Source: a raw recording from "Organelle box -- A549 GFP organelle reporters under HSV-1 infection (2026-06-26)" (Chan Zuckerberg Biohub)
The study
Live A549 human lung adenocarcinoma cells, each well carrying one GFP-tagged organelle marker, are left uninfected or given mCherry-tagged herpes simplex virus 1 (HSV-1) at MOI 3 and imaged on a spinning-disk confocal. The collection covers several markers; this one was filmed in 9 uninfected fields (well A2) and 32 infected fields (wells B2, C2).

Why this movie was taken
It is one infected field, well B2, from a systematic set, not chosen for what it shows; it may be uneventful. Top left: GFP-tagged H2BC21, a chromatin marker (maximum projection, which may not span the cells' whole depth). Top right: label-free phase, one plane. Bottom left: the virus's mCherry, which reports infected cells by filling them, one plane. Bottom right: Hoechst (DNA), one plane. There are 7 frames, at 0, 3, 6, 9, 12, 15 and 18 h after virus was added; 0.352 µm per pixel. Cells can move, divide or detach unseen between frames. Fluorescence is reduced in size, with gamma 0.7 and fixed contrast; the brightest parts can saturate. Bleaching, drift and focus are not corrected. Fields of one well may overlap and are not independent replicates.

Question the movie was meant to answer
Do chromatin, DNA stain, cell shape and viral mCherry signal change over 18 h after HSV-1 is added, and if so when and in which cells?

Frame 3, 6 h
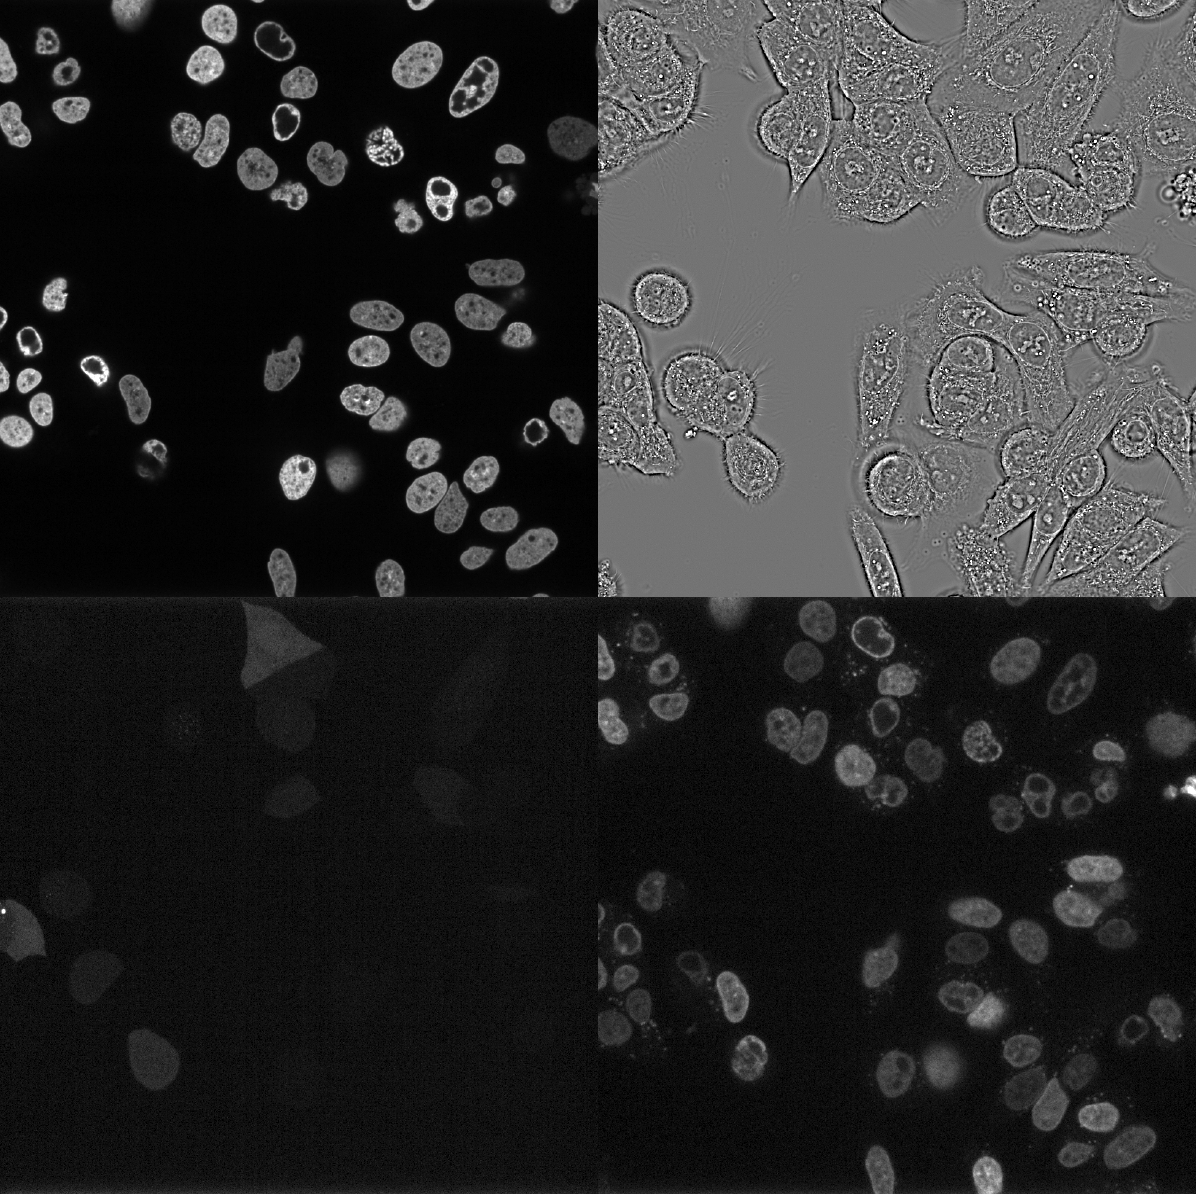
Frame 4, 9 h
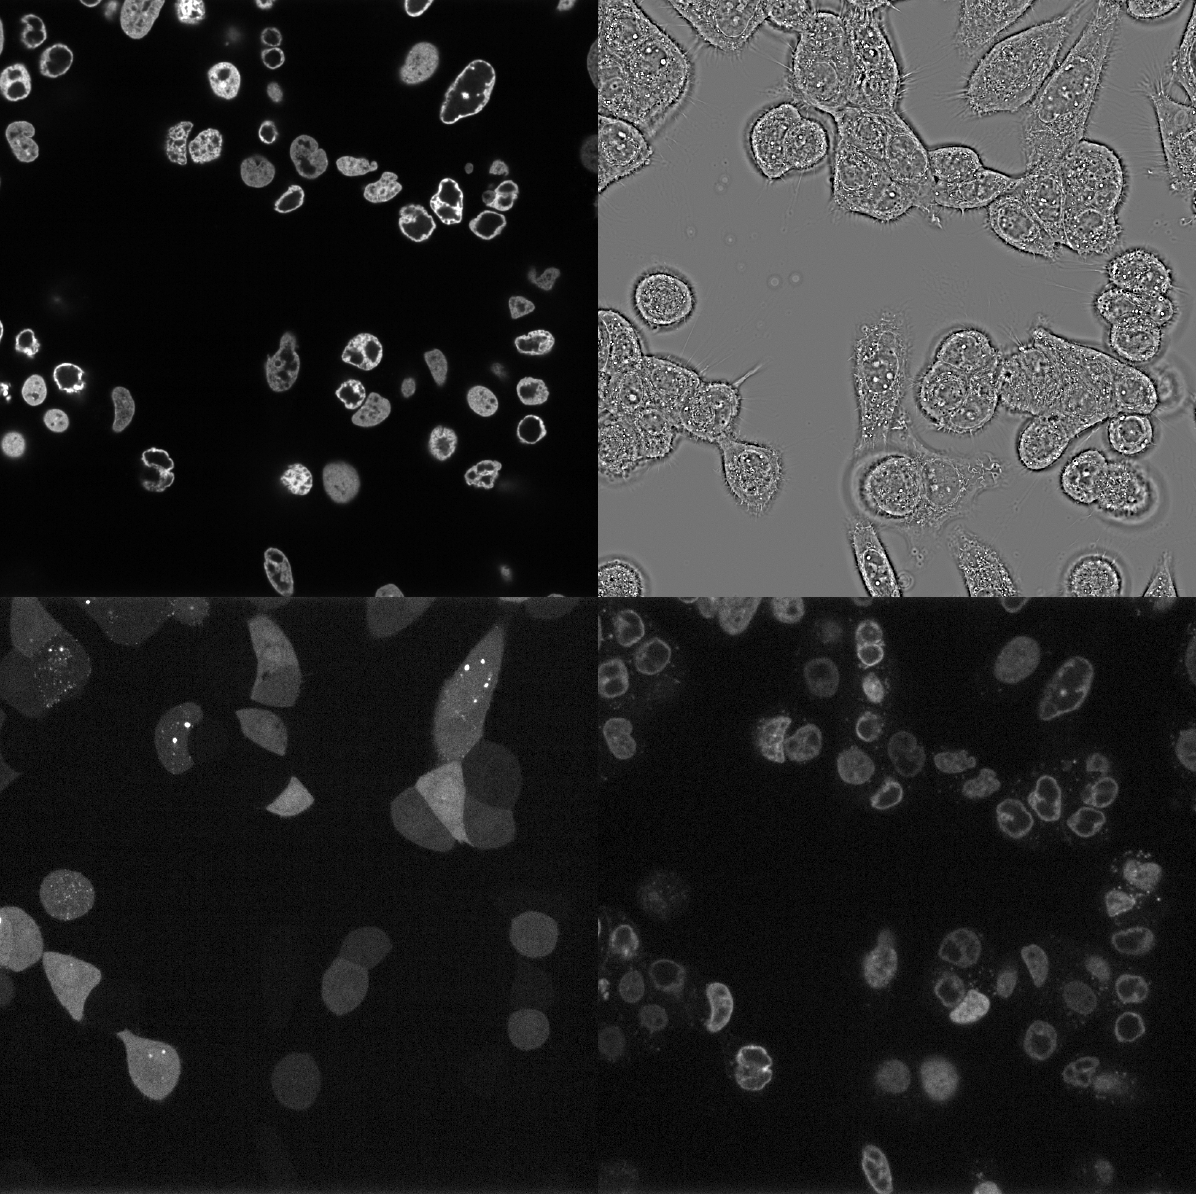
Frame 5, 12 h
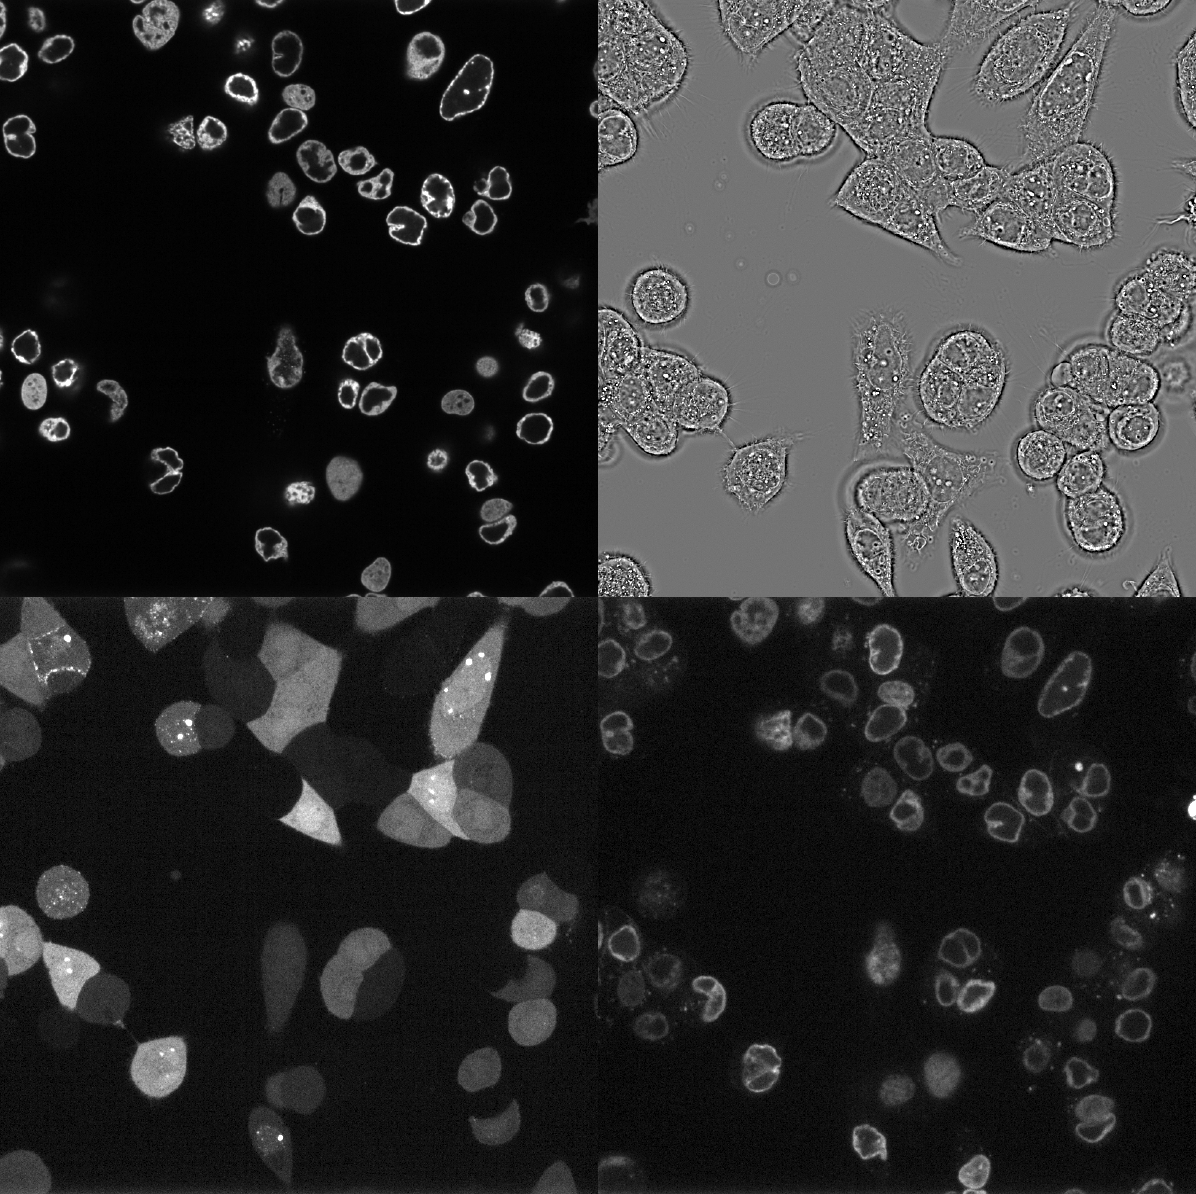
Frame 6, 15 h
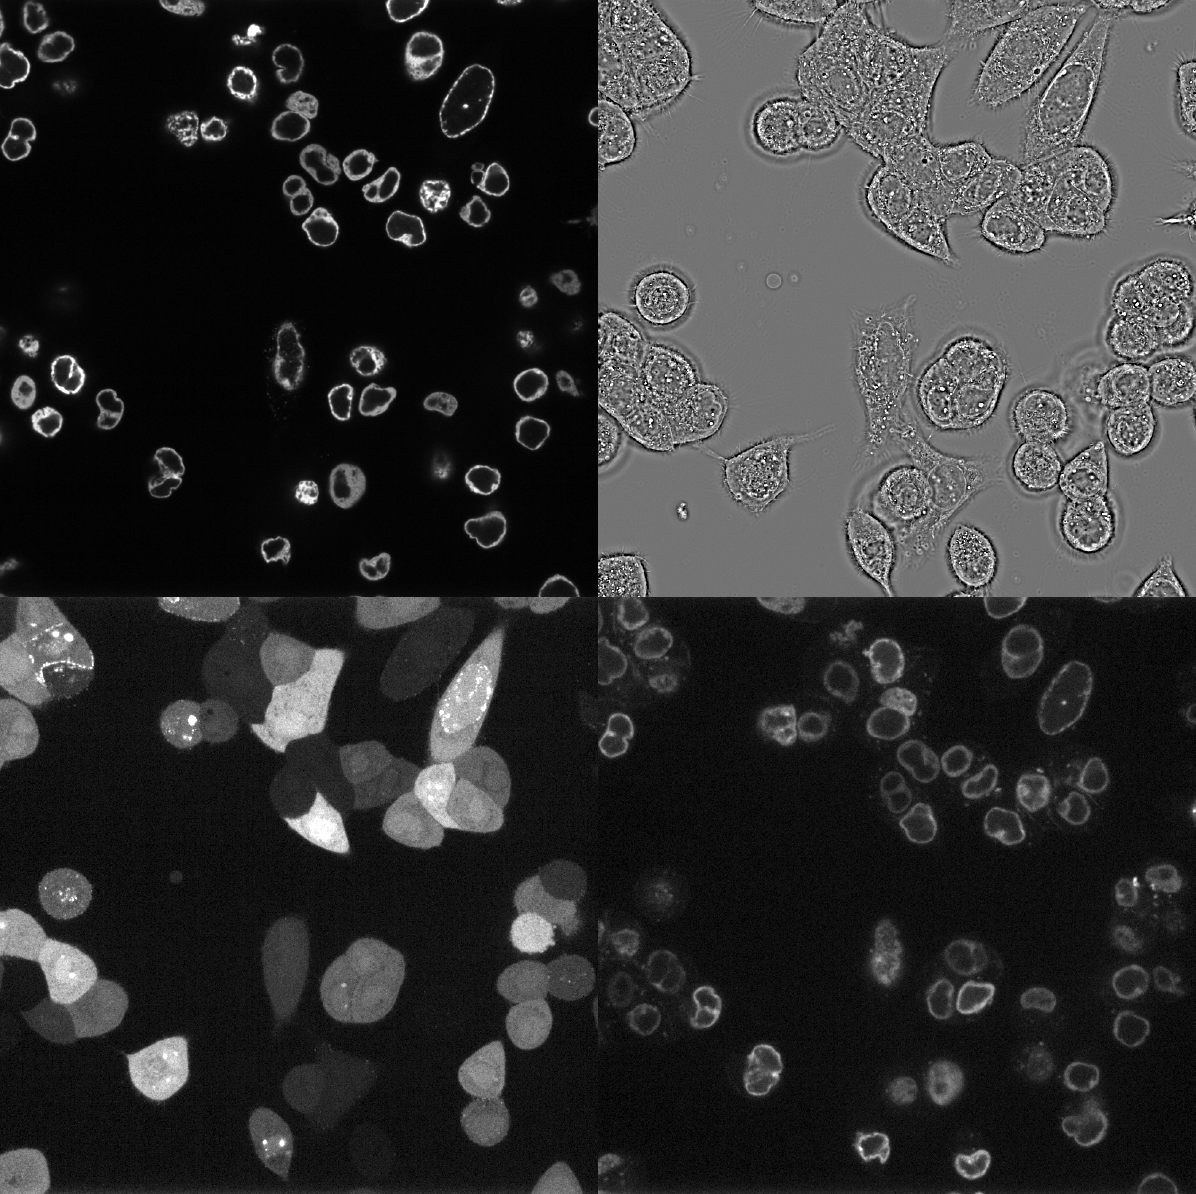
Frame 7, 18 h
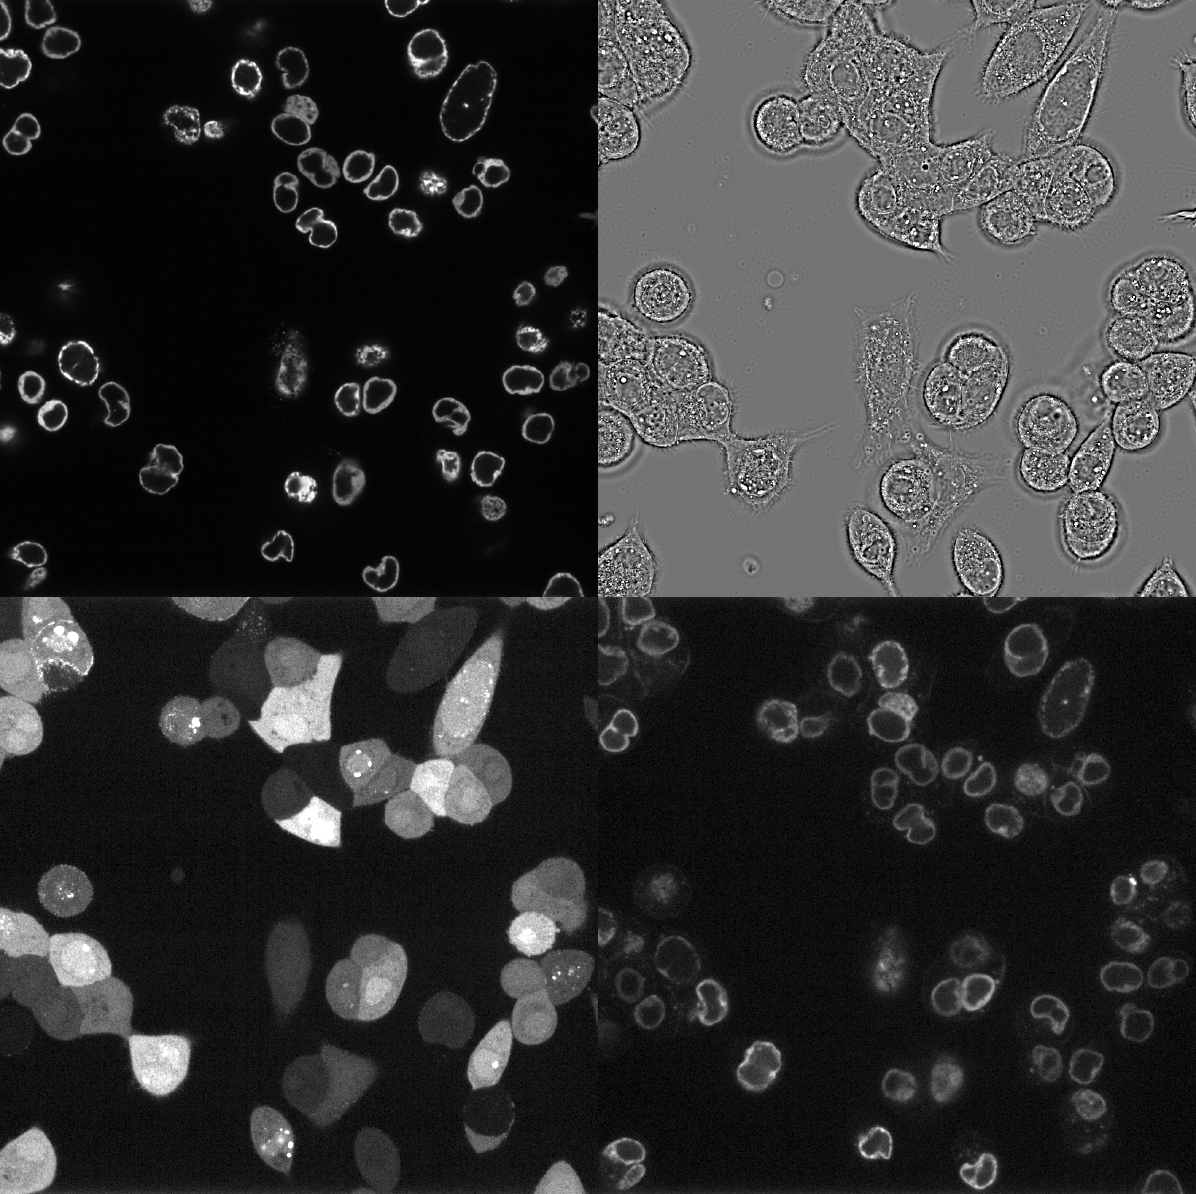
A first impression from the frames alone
Some nuclei are fully voided or rimmed while viral mCherry stays low for hours, next to very bright cells. Seen: the neighbour of the long-nucleus cell has a large void at 12 h with barely any mCherry and is rimmed but still dim at 18 h. A rounded lower-right cell is voided from 9 h and stays near mCherry background. Another dim cell in the strand stays dim at 15-18 h while touching a very bright one. Known: chromatin marginalisation usually goes with replication-compartment growth. Inference: chromatin displacement and strong reporter expression may be separable, for example by a block after genome replication starts, a reporter-defective genome, co-infection competition, or non-viral chromatin change. Late onset alone explains it less well, because the last cell of the central cluster to turn on became its brightest within about 6 h.

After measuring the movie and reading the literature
Chromatin pushed aside while viral reporter stays dim
In 9 of 102 tracked herpes-infected lung cells the host chromatin was pushed to the nuclear edge, yet six hours later the virus's red reporter was still at least three times dimmer than typical; why is untested.

When HSV-1 replicates, growing compartments push host chromatin to the nuclear rim. The first reader saw cells with this rearrangement whose viral mCherry stayed low. First the limit: nothing here marks viral DNA or a second viral gene, and the reporter's promoter is not stated, so the cause is untested.

The observation holds for two of three named cells. Beside the long nucleus, a void reaches 0.63 at 18 h while mCherry is only 74, though still rising; the long nucleus reads near 600. A strand cell keeps a void of 0.53-0.56 from 12 h with mCherry flat at 36, 45 and 34, touching a cell that reaches 982. The rounded lower-right cell stays at background, but its nucleus shrinks and condenses and it may be dying.

Across four infected fields, 9 of 102 tracked cells remain below 90 six hours after voiding, against a median near 300; only 3 are below 50. I looked at every dim track and removed one tracking error. Of the nine, five are flat with reporter present, three still rise slowly, and one stays at background. All three other infected movies contain verified cases. In two uninfected movies, 1 of 550 nucleus-frames passed the void threshold, with no sustained voiding.

Projection did not make this. A GFP maximum projection can hide voids but should not create them, and scoring voids on the single-plane Hoechst gives 10 of 92. An unlucky optical section remains a small possibility.

Is it only lateness? For some cells, perhaps. As a general account it does poorly: from level 20-60, cells at or before voiding reach a median 146 in three hours, already-voided cells 34; but that is 73 cells against only 3. With Hoechst timing there are 6 such cells, median 69, one of which jumped to 252. The next level bin agrees (183 versus 106; 42 and 15 cells). Cells also keep their rank after voiding (rho 0.93 from +3 to +6 h). Against a smooth spread, a two-group fit is preferred. Void and mCherry still correlate (rho 0.32-0.55), so the two are loosely coupled, not independent.

The commonplace account is strong. In PMC5161387, relative mCherry brightness of HSV-1-infected cells is largely kept through infection and correlates with how many genomes replicate. That a few genomes could still build a large compartment is my inference. What I did not find in print, in the passages and searches made, is low reporter and advanced chromatin displacement followed in the same cells. A practical caution: an mCherry threshold would miss some remodelled nuclei, here about 9%.

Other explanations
(a) Late onset alone: disfavoured for the 5 flat cells. It remains possible for the 3 that still rise, for the long nucleus's neighbour (20, 58, 74), and is likely for (285,191) and (382,574), rising 58 to 97 and 18 to 85 at 18 h. About 12% as the main cause.
(b) Reporter-defective or silenced genomes, or late translational shutoff, with near-normal compartment growth. Fits flat plateaus such as C_2_12 (276,483), 25/29/31/29 while void grows .63 to .77. Not excluded. About 15%.
(c) Degenerating cell or non-viral chromatin change: plausible for the lower-right cell (448,464) and B_2_0 (291,52), mCherry 8/8/6, about 50% for those two; about 5% overall.
(d) Optical section or focus: about 3%. A plane partly outside a flat cell would dim it, and axial alignment of channels is not documented.
(e) Suppression by bright neighbours: rho -0.03, -0.66 (p=0.003), 0.06, 0.28 in the four fields. One field supports it, three do not.
(f) Competition between co-infecting genomes: cannot be tested here.

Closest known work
NEAREST: PMC5161387 (opened). HSV-1 with CMV-driven mCherry: relative fluorescence per cell is largely maintained over 16-18 h, tracks viral gene expression, and correlates with the number of genomes that replicate (Pearson 0.50-0.57). Same: persistently low and high infected cells. Differs: no chromatin readout in the passages read; Vero and HFF; MOI 10 and 100; nuclear reporter. Left as new: only that low-reporter cells can show advanced chromatin displacement, followed cell by cell.
PMC6832731 (opened): H2B-ECFP or Hoechst with EYFP-ICP4; compartment growth and marginalisation are concurrent. No relation to reporter level in the passages read; cells for X-ray tomography were picked by EYFP.
PMC5676043 (opened): lag, slope and total of a CFP reporter vary greatly between H1299 cells; chromatin shape not related in the passages read.
PMC6570482 (opened): viral expression 1% to >30% in highly infected cells, plus abortive cells.
PMC7948757 (opened): dual reporter; stage varies between cells at one time.
PMC5138200 (opened): number of expressing genomes per cell. PMC10901367 (opened): at the high dose 55.7% of YFP-positive neurons turn RFP-positive.
Abstract only: PMC5671993, onset varies by more than 3 h; PMC10317221, vhs-VP22 uncouples cytopathic effect from virus production.

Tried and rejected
Could the excerpt have made it? GFP is a maximum projection: it can fill or hide a void but should not create one within the captured depth. mCherry and Hoechst are single planes; repeating the analysis on Hoechst voids gives the same result, so the projection is not the source. Section position could dim flat cells and is not fully excluded. Gamma was undone; averaging was not used on single-cell values. Frames every 3 h can misplace void onset by up to 3 h.
Nuclear exclusion, saturation and uneven illumination: judged unlikely.
Predictors of dimness: nuclear area, starting GFP and starting area unrelated; 18 h Hoechst rho 0.27 and void rho 0.32.
Tracking: nearest neighbour over 3 h. B_2_0 (167,142) switches cells and was removed after viewing all ten dim tracks. Bright tracks were not checked by eye one by one, so the denominator and the rank correlations carry some tracking error. The individual-cell 'onset' labels printed in a check are 3 h too early; a check gives correct ones.
The void score misses voids in fragmented or shrunken nuclei. Earlier per-interval p-values reused cells and are superseded by a check.

